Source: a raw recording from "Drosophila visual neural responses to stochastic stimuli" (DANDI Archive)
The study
The authors alter ion channel expression in single cell types of the fly motion-detection circuit and ask how the timing of these inputs sets the speed tuning of motion detection. T4 (light edges) and T5 (dark edges) are direction-selective; T4 receives excitation from Mi1 and Tm3 and inhibition from Mi4 and the amacrine cell CT1.

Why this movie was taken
It is one of many recordings across genotypes, not chosen for what it shows. A living female fly has RNAi against the calcium channel cacophony in CT1; the imaged T4 and T5 cells carry GCaMP6f, brighter when calcium rises. Left panel: fluorescence at fixed contrast. Right panel: dF/F against each pixel's 25th percentile in this clip, from -24.7% (black) to +546.0% (white). The session used visual stimuli including isolated bars, but what was shown when is not stored. The clip covers 0 to 59.69 s: 195 frames, each averaging 4 raw frames (about 0.31 s at the stated 13 Hz; a series header says 3 Hz, taken as an error), from the first 780 of 12762. Smoothed by 1 px; apparently already motion-corrected, so black margins and jumps can occur; bleaching uncorrected. Horizontal stripes or uniform flicker are probably stray stimulus light. Scale not recorded; orientation may be rotated or mirrored.

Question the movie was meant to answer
How do T4 and T5 cells respond to visual stimuli when cacophony is targeted in CT1?

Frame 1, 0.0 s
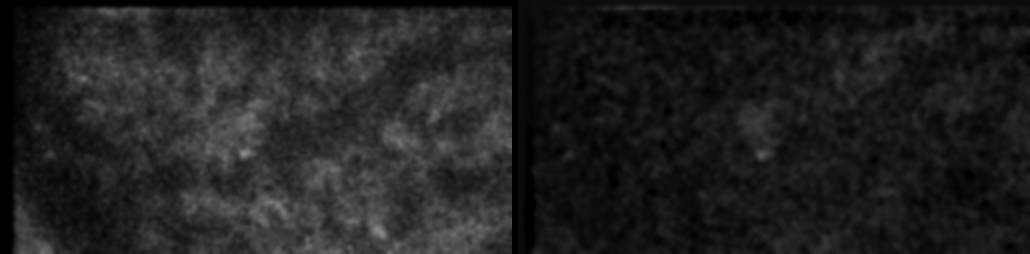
T4 and T5 neurons are mostly near resting calcium here: GCaMP6f is dim across the neuropil, and dF/F is close to each site's low reference level. The diffuse bands separated by darker gaps are probably their axon terminals in the lobula plate, where, in other work, four layers each prefer a different motion direction, though layers cannot be assigned from this frame.

Each T4 or T5 cell compares inputs from neighbouring points in the visual field. In T4, Mi1 and Tm3 excite while Mi4 and CT1 inhibit; motion in the preferred direction lets excitation act before offset inhibition cancels it. T5 does the equivalent for dark edges, also receiving CT1 input. CT1 is a single large GABAergic cell whose many terminals work almost independently, column by column. Cacophony is the voltage-gated channel that admits calcium to drive transmitter release, so knocking it down should weaken or retime CT1's inhibition, and the question is how T4 and T5 responses change.

One cluster of terminals is already modestly active, with a brighter spot at its edge that may be a single bouton or neurite. This could be the tail of a response to a local stimulus or spontaneous activity; without stimulus timing, the frame cannot decide.

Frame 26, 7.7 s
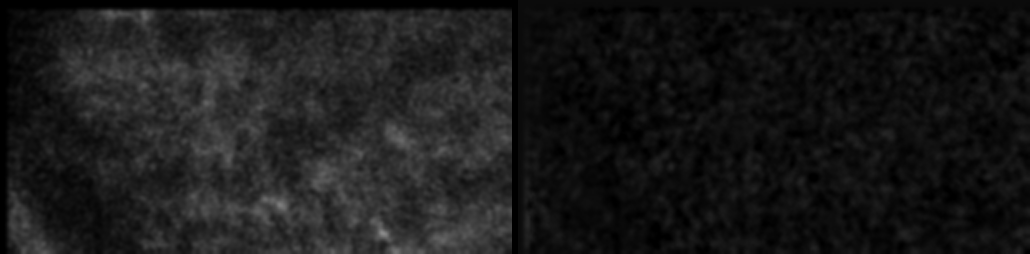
T4 and T5 cells fire a strong, brief burst at the very start and then return to rest. At 0.3 s a broad oblique group in the upper neuropil, silent a frame earlier, jumps to about 200% dF/F on average and above 300% at its brightest sites, together with terminals at the field's edge and a spot at the lower edge. The upper group has lost more than half of its signal by 0.9 s, while the edge group holds until about 1.5 s and a thin bent process nearby stays weakly active until about 2.2 s. The small cluster seen at 0.0 s fades within the same second.

Such rapid, staggered decay fits calcium being pumped out of small terminals, with GCaMP6f unbinding within a few hundred milliseconds. Since the map is retinotopic, the move from upper group to edge could follow a stimulus, or these sites may simply have been driven together and cleared at different speeds; the recording starting up could also trigger them.

From about 3 s the cells stay quiet. The slight overall dimming until about 7 s could be bleaching or settling calcium.

Targeting CT1 evidently does not make these cells fire calcium transients continuously, though a raised steady calcium level would be hidden by normalising each site to itself.

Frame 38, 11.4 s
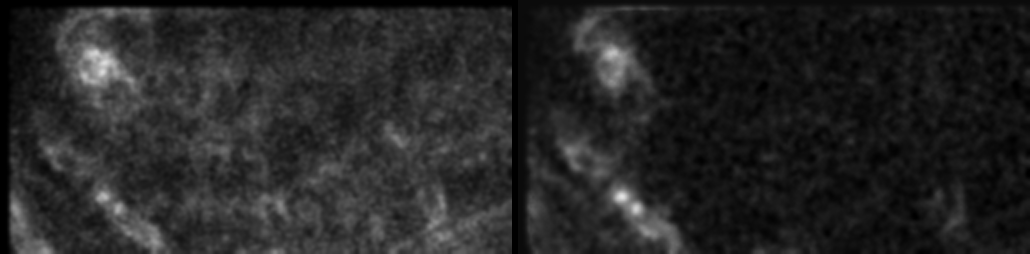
T4 and T5 neurites at one side of the field switch on in quick succession, ending the quiet period. At 11.1 s two adjacent boutons near that margin are strongly active almost alone; by 11.4 s they have dimmed, and slightly farther into the field a rounded cluster and a separate oblique band have risen, with two further bouton-like spots in the band reaching several times their reference fluorescence. Onset a frame apart at neighbouring places already suggests an edge entering successive receptive fields, opening calcium channels in one set of cells after another. Activity starts at about this time and side in two other flies with the same knockdown, so a shared visual stimulus is likelier than a chance spontaneous burst.

A weaker event came first: one bent neurite on the opposite side lit at 8.6 to 8.9 s, peaked near 9.8 s and again at 11.1 s, and was still weakly active at 11.4 s, probably a single cell or a few receiving a longer drive. The rounded cluster and the corner of the field also rose faintly from about 9.5 s.

Most of the neuropil stays at rest, so activity remains local despite targeting CT1; whether direction selectivity or timing is altered cannot be judged without the stimulus record.

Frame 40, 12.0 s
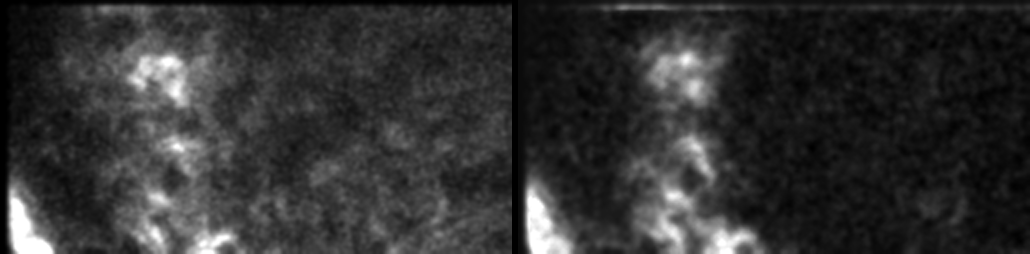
Activity now travels across the T4 and T5 population. The rounded cluster and oblique band active at 11.4 s fade within about 0.3 to 0.6 s, while neighbouring neurites further into the field switch on, and by 12.0 s the active sites form a patchy column spanning the neuropil. Resting neurites elsewhere hold position to within a small fraction of this advance, so tissue movement is not the cause. In a retinotopic map, an advancing strip is what a bar or edge would produce as it drives successive columns, probably with each terminal's calcium rising and then being cleared behind it. Similar advances occur at the same time in two other flies with this knockdown and in a control fly, which points to a shared visual stimulus rather than spontaneous activity.

A separate group at the field's corner, weakly raised since about 9 s, brightens sharply by 11.7 s and further by 12.0 s, perhaps another layer or region with its own drive.

Despite targeting CT1, activity stays confined and switches off quickly. Residual inhibition, or simply the end of excitation, could explain this.

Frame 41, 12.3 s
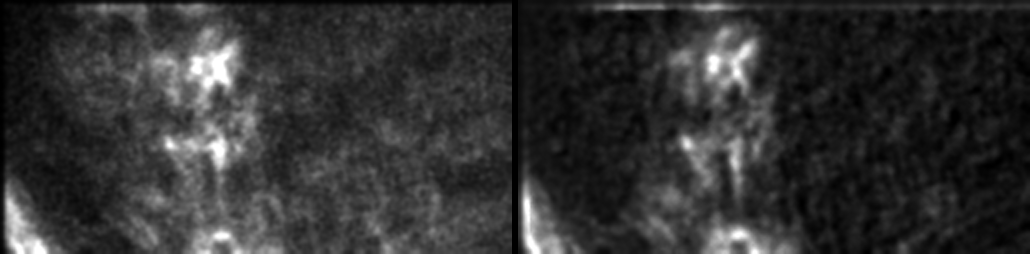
The wave of calcium moves on to the next T4 and T5 neurites within one 0.3 s frame. In the upper neuropil, the terminals that led at 12.0 s are fading while bouton-like spots and a branching process further into the field switch on; midway down, a thin upright neurite lights ahead of an oblique one that is still active. Any tissue shift looks small and, if anything, runs the other way, so the advance is probably real recruitment, as expected if an edge drives successive retinotopic columns.

The switch-off is uneven: the oblique neurite and an arc of terminals at the field's lower edge stay active while their neighbours dim. Cells may differ in drive, calcium clearance or direction preference. The corner group, which was still rising at 12.0 s, is now waning too.

Most neurites ahead of the strip remain at rest, apart from a weak rise in one upright neurite far across the neuropil. With cacophony targeted in CT1, responses thus still form a narrow moving strip, though its width and duration need a control for comparison.

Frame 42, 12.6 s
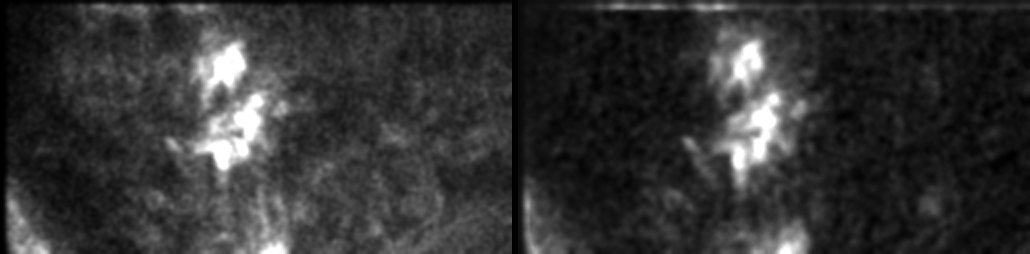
T4 and T5 neurites in the middle of the neuropil now join the sweep with a very strong calcium rise. Sites only weakly above rest at 12.3 s climb about threefold within one frame to bright, bouton-like terminals joined by processes, and the upright neurite that led there brightens further. A weak start followed by a steep climb fits growing depolarisation opening voltage-gated calcium channels, exaggerated by GCaMP6f's nonlinear response to calcium.

The wave keeps its direction. In the upper group the trailing spot dims as the branching process ahead of it intensifies; the oblique neurite fades in place, which argues against tissue shift. The lower-edge arc, which outlasted its neighbours at 12.3 s, has also switched off as terminals further along light up, so its persistence was brief.

The middle sites reach the top of the dF/F range, as some earlier terminals did from 11.7 s, so their peaks cannot be ranked. The total active area is no larger than at 12.0 s: one set of cells is replacing another rather than the response building up. Whether weakened CT1 inhibition boosts the amplitude cannot be told without a control.

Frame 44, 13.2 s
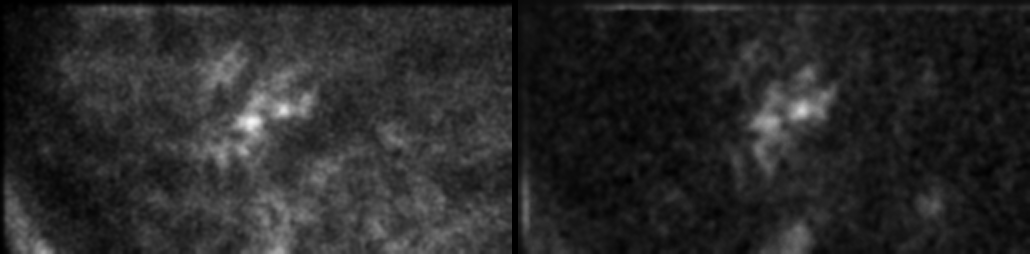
The T4 and T5 response in the middle of the neuropil is now collapsing, after one last step forward. By 12.9 s the upper terminals and the upright neurite in the middle group had dimmed, while a bouton just ahead of the group rose from moderately active to as bright as its neighbours. By 13.2 s that bouton had lost about a third of its signal and the boutons behind it about half, leaving a weakly lit process beyond them, and the lower-edge terminals had also waned.

Until now, fading at the rear was matched by strong recruitment at the front. Here leading and trailing sites decline together, and the neurites immediately ahead stay at rest; only one upright neurite on the far side of the neuropil holds a weak signal. Excitation has probably left these cells' receptive fields, and the next columns may be sparsely labelled or not driven. Resting neurites look slightly blurred at 13.2 s, so a small focus shift may exaggerate the drop.

The fall within about 0.3 s shows that calcium entry ends promptly and clearance is fast. Targeting CT1 has therefore not abolished rapid switch-off, but whether it slows it needs a control.

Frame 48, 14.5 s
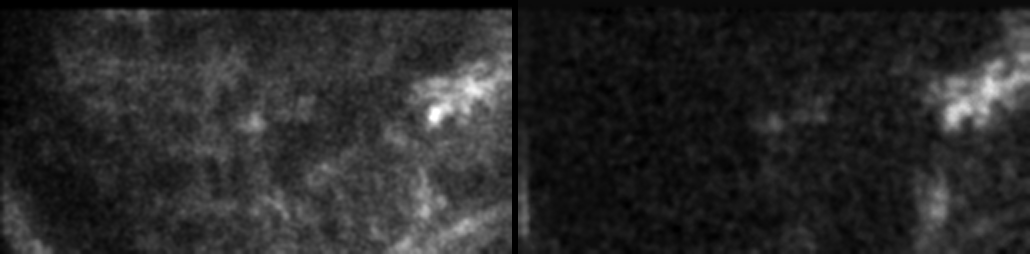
The sweep appears to reach the far side of the neuropil: a second group of T4 and T5 terminals at the field's edge, well apart from the middle group, fires strongly as the first finishes decaying. These neurites stay at rest until 13.8 s, rise faintly at 14.2 s and within one more frame form a brightly active, branching band. The labelled neurites in between stay mostly quiet, so recruitment is not visible step by step, but the band lies where the front would be at 14.5 s if it kept the pace it had from 11.1 to 13.2 s. The same edge reaching later retinotopic columns across sparsely labelled or unresponsive ones is therefore the simplest reading; a separate stimulus is possible. A small tissue shift occurs, but it is too slight to create this band.

Below the band, an upright neurite already weakly active at 13.2 s builds more gradually, so the cells differ in onset.

The middle terminals lose most of their signal by 13.5 s, then fade slowly, leaving a faint bouton and process. That tail probably reflects residual calcium and indicator unbinding; slower withdrawal of excitation or weakened CT1 inhibition cannot be excluded.

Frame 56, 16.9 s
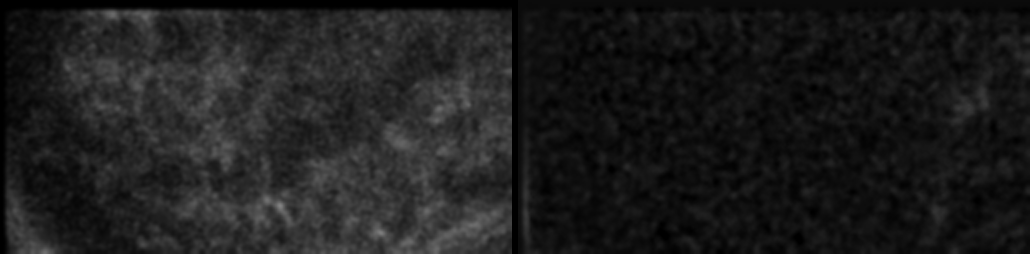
The second group of T4 and T5 terminals switches off in two phases, and the imaged neuropil returns close to rest. The branching band holds its calcium until 14.8 s, then drops steeply by 15.4 s: its outermost part is almost silent, while the inner terminals keep a modest signal that fades to a trace by 16.9 s. The upright neurite below stays active at 15.4 s, after the band has collapsed, and declines by 16.0 s. This later turn-off matches its slower build-up, so these cells probably receive differently timed drive.

The residual activity in the middle group is essentially gone by 15.4 s, and no new group is strongly recruited.

The fast drop suggests that most calcium entry stopped as excitation ended. The tail, lasting over a second, outlives typical GCaMP6f unbinding, so lingering calcium or weak continued input probably contributes. Both groups show such a tail; weakened CT1 inhibition could prolong it, but only a control would tell.

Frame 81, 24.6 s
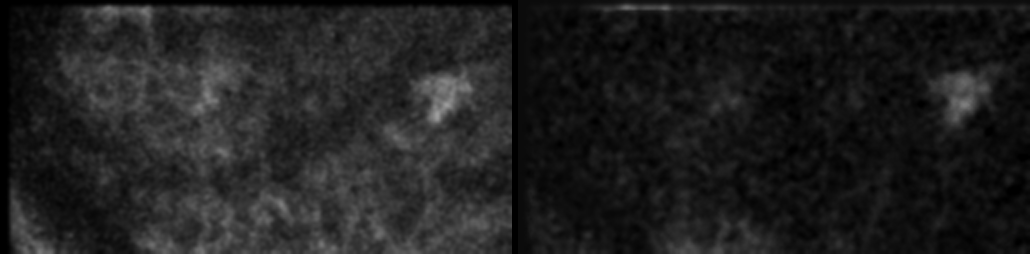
T4 and T5 terminals go through a quiet spell and then begin another sweep, starting from the same side as the one at 11 s. The second group flickers faintly from 22.2 s while other sites rest. At 23.4 s a chain of neurites near the corner side lights; it shifts slightly inward by 23.7 s and is off by 24.3 s. At 24.0 s terminals at the lower edge, farther along, jump to over 200% dF/F; they drop by more than half within a frame, leaving a weaker patch that spreads along the lower edge by 24.6 s, with a small upper spot at 24.3 s.

This order again suits an edge driving successive retinotopic columns, and activity advances the same way at this time in two other flies with the knockdown and in a control, so a shared stimulus is likely. Here it recruits fewer and mostly different sites than the first sweep, perhaps because the edge has the opposite contrast and drives the other cell type.

The second group fires out of this order: it builds from 23.4 s, peaks at 24.3 s and is already fading at 24.6 s. It overlaps the terminals that fired around 14.5 s, so these cells recovered and can be driven again. With CT1 targeted, activity still returns to rest between bouts.

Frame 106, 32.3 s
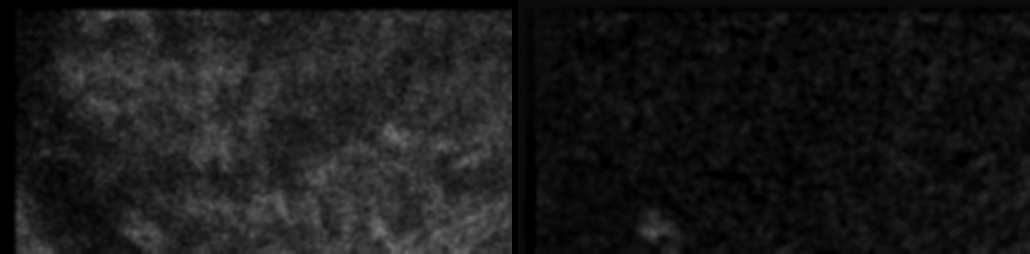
T4 and T5 activity completes its crossing in widely spaced steps, then almost dies away. As the second group fades to near rest by 25.8 s, bouton-like terminals low in the neuropil are active from 25.2 to 26.5 s, with a patch of upper neurites from about 25.5 s. At 26.5 s a bent neurite with finer branches switches on abruptly on the far side; it peaks at 26.8 s, as the lower terminals go dark. The steps continue in the order begun at 23.4 s, so one edge crossing retinotopic columns, with sparse cells responding, explains them better than separate stimuli. The lower terminals have little part in the strong sweep of 12 s, which fits cells with different contrast or direction preference.

The bent neurite then decays slowly and unevenly: its fine branches are largely dark by 28.3 s, while the thicker stem is still at half its peak at 28.6 s, faint at 29.8 s and silent by 31.1 s. A thick process has less membrane per volume, so it probably clears calcium more slowly; prolonged drive or weakened CT1 inhibition could also contribute.

A small terminal cluster near the lower edge never quite returns to rest and remains weakly raised at 32.3 s.

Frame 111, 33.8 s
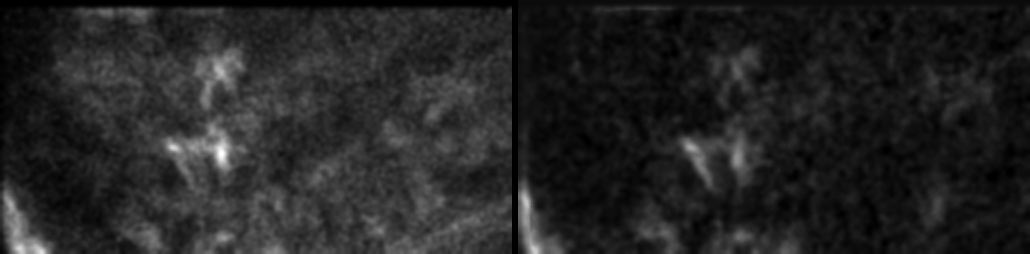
T4 and T5 neurites respond in a new sequence that starts on the opposite side: calcium rises at the field's far edge, moves inward, then appears in separate groups nearer the corner side. Terminals at the far edge switch on within one frame at 32.6 s. By 33.2 s activity has shifted to a bouton and branches further in, with a thin upright process lighting below; this group is nearly silent by 33.8 s. As it fades, an oblique neurite in the middle of the neuropil rises at 33.5 s, and by 33.8 s it and an upright neighbour are strongly active, along with an upper branching group.

This order suits an edge crossing the retinotopic columns in the direction opposite to the sweep at 11 to 14.5 s, though the neurites in between stay mostly quiet, perhaps from sparse labelling or different tuning. Two other flies with this knockdown and a control also begin responding within about a second, so a shared stimulus is likely.

The corner terminals brighten strongly from 33.5 s, too much for the small tissue shift to explain, so they are driven before the moving front has come near them.

With CT1 targeted, the first group still rises and decays in just over a second, so its response remains brief.

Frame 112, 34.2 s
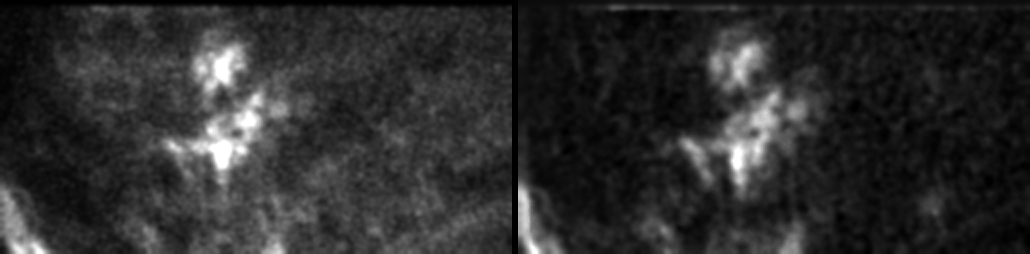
T4 and T5 neurites in the middle and upper neuropil fire together, their calcium climbing steeply within one 0.3 s frame. The upright neurite, already active at 33.8 s, more than doubles its signal, and bouton-like terminals beyond it, barely above rest a frame ago, switch on as a connected patch with a weaker bouton at its edge. The upper branching group strengthens in parallel, and a small lower-edge terminal joins. The oblique neurite hardly rises further. The amplitude is far too large for tissue shift.

These are the sites that peaked near 12.6 s, in nearly the same pattern and again in the local order oblique, upright, then beyond. Yet the activity has come from the opposite side of the neuropil this time. The same terminals therefore respond in sweeps running opposite ways. The local order may thus reflect how these cells switch on, for example thin neurites crossing threshold before their neighbours, rather than the direction of the edge. Broad direction tuning is one explanation; terminals of cells with different preferred directions lying too close together to separate is another.

With CT1 targeted, the response stays confined; whether it is larger than normal, or less directional, needs the stimulus record and a control.

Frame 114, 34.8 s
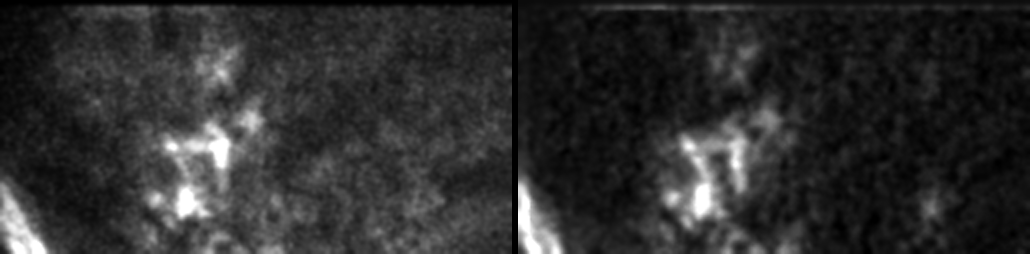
The middle T4 and T5 group peaks and then shuts down, as activity resumes its travel toward the corner side. At 34.5 s the upright neurite and the boutons beyond it reach their highest calcium of this sweep, although the upper group and the outermost bouton are already fading. By 34.8 s the boutons beyond have dropped by half and the upright neurite is weaker too.

Within that same frame, a very bright bouton with smaller satellites appears near the lower end of the oblique neurite, which brightens again instead of fading. This undoes the small forward step of the last second, but it continues the direction in which activity entered the neuropil at 32.6 to 33.2 s, and two other flies with the knockdown show activity travelling that way at this time. The simplest reading is one edge still crossing the retinotopic columns, with the middle group's local order a detail of those cells, rather than a reversal of the stimulus. A small focus shift may add to the jump.

With CT1 targeted, neighbouring terminals can still turn off and on independently within about 0.3 s.

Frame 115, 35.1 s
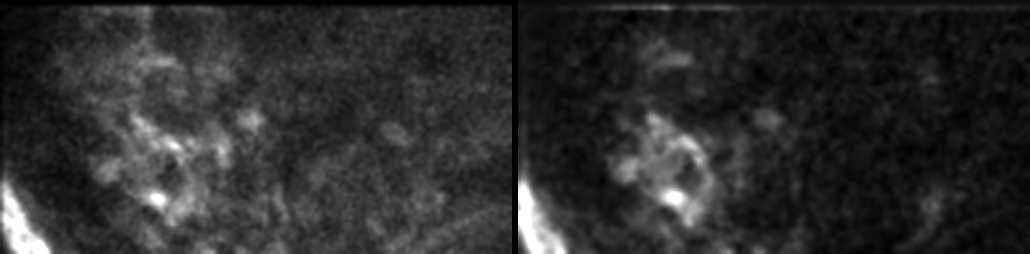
The calcium response of the T4 and T5 cells keeps moving toward the corner side, against the direction of the sweep at 11 to 14.5 s. Within one 0.3 s frame the upright neurite loses about two-thirds of its signal and the brightest bouton of 34.8 s dims. Terminals further along this path switch on: a new, very bright bouton, a dimmer patch beside it and branches that, with the fading oblique neurite, form an arc. The upper neuropil shows the same step, its earlier group fading as a short process on the corner side of it lights.

A lone bouton left behind the front keeps its position, so sideways tissue shift cannot explain this, though resting neurites look slightly sharper and a small focus change may contribute. Parallel advance at two levels supports an edge moving this way across the retinotopic columns.

Many of these neurites differ from those lit here at 12 s, which would fit cells tuned to the opposite direction, whereas the middle group answered both sweeps alike. Direction preference may therefore be clear at some sites and not at others, but the stimulus record would be needed to show it.

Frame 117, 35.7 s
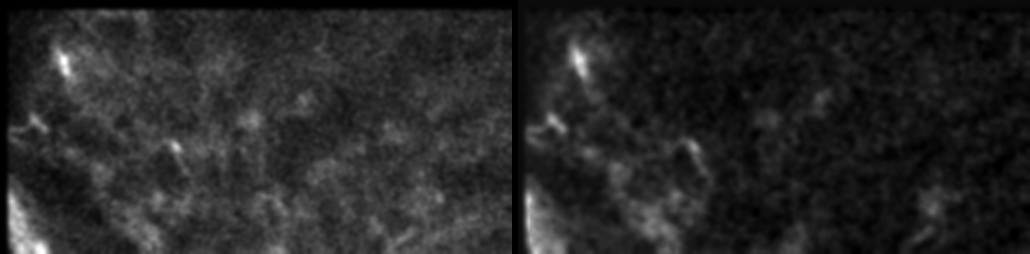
The sweep of calcium continues through the T4 and T5 neurites and reaches the margin of the field on the corner side. At 35.4 s the brightest bouton of 35.1 s has dropped steeply, while the dimmer patch ahead of it has become a very bright bouton. By 35.7 s that one is nearly off too, and two thin neurites farther along, quiet a frame earlier, have switched on at separate levels. The lone bouton behind keeps its position, so tissue shift cannot produce this, though a focus change may alter individual brightness.

From the far edge at 32.6 s to this margin at 35.7 s, activity has crossed the whole field in about three seconds, the reverse of the crossing at 11 to 14.5 s and at a similar pace. That is what an edge moving the opposite way over the same retinotopic columns would produce.

The hooked remnant of the arc, a diffuse lower patch and the corner group outlast the boutons, perhaps from slower calcium clearance or continued drive. With CT1 targeted, individual boutons can still lose most of their signal within one 0.3 s frame.

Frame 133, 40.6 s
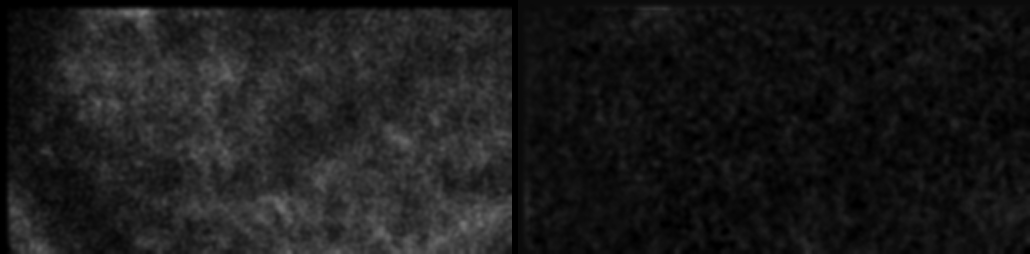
The T4 and T5 cells switch off and the imaged neuropil returns to rest. The two thin neurites at the end of the sweep and the hooked remnant of the arc are almost silent by 36.6 s, and no strong new sites light up. Excitation has probably ended here, as when an edge leaves these cells' receptive fields or disappears.

Other sites fade more slowly. The lone bouton in the middle group keeps about 50 to 70% dF/F until 37.5 s, as does a terminal cluster across the neuropil; the diffuse lower patch is gone by about 36.9 s, and the corner group decays smoothly until about 38 s. Many terminals with slightly different timing, slower calcium clearance or weakened CT1 inhibition could produce such tails. The resting neuropil texture persists, so loss of focus is unlikely to explain the silence.

This quiet spell resembles the earlier ones after about 3 and 17 s. Two other flies with the knockdown keep some isolated activity here, but the moving response has stopped in them too, which fits a pause between stimuli. With CT1 targeted, even this strong sweep leaves no obvious self-sustaining activity.

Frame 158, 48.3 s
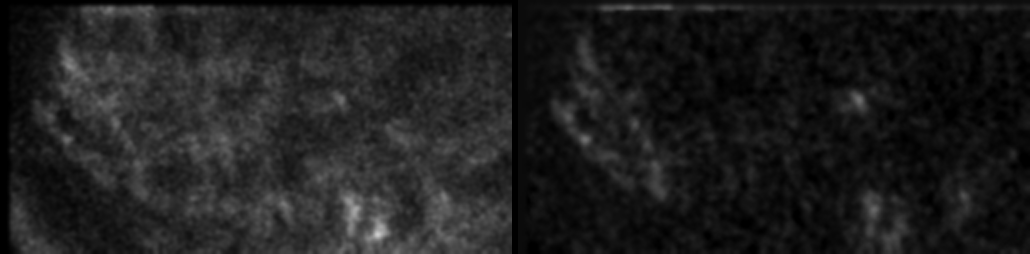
T4 and T5 neurites carry another sweep from the far side of the neuropil to the corner side. A patch at the far edge first rises and falls alone between 42.2 and 43.7 s. From 45.2 s a bent neurite on that side, the one that lit at 26.5 s, is active for over a second alongside a faint patch farther in. At 46.8 s a diffuse column appears in mid-neuropil and peaks at 47.1 s; by 47.7 s a ring of boutons next to it has taken over, at 48.0 s a short chain beyond that, and at 48.3 s two curved chains near the opposite margin.

The steps are continuous from frame to frame, as an edge crossing retinotopic columns would produce, in the same direction as the sweep of 32.6 to 35.7 s. The same movement occurs at this time in two other flies with the knockdown and in a control, so spontaneous bouts are unlikely. Lower terminals and an isolated bouton, active from 47.1 to 48.6 s away from the front, suggest other drive or tuning. The corner group, strong in the sweeps at 12 and 35 s, stays silent, perhaps because it prefers the other contrast polarity.

With CT1 targeted, the column still turns off within about 0.9 s.

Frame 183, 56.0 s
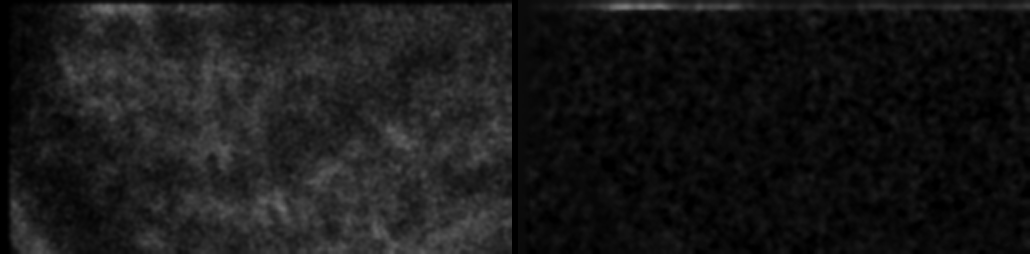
The T4 and T5 cells finish this sweep and return to rest. By 48.9 s the two curved chains of boutons and the isolated bouton have fallen to near baseline. The lower terminals also drop almost to rest by 49.2 s, then one bouton among them brightens again briefly at 49.5 s, so they were driven twice rather than held active. A faint, diffuse group in the upper neuropil near the former chains rises between 49.5 and 50.8 s, and a short neurite beside it is weakly active from about 50.5 to 51.4 s; all are silent by 52.0 s. These late, low signals are probably weak responses of a few cells after the edge has passed, or a small unrelated drive.

From 52.3 to 56.0 s no site is active in any frame, although the resting neurites remain visible, so lost focus is unlikely. Other flies with this knockdown are also quiet then, as in the earlier silent spells, which fits a pause between stimuli. With CT1 targeted, the population again settles without sustained firing; whether its responses are prolonged or less selective still needs stimulus timing and a matched control.

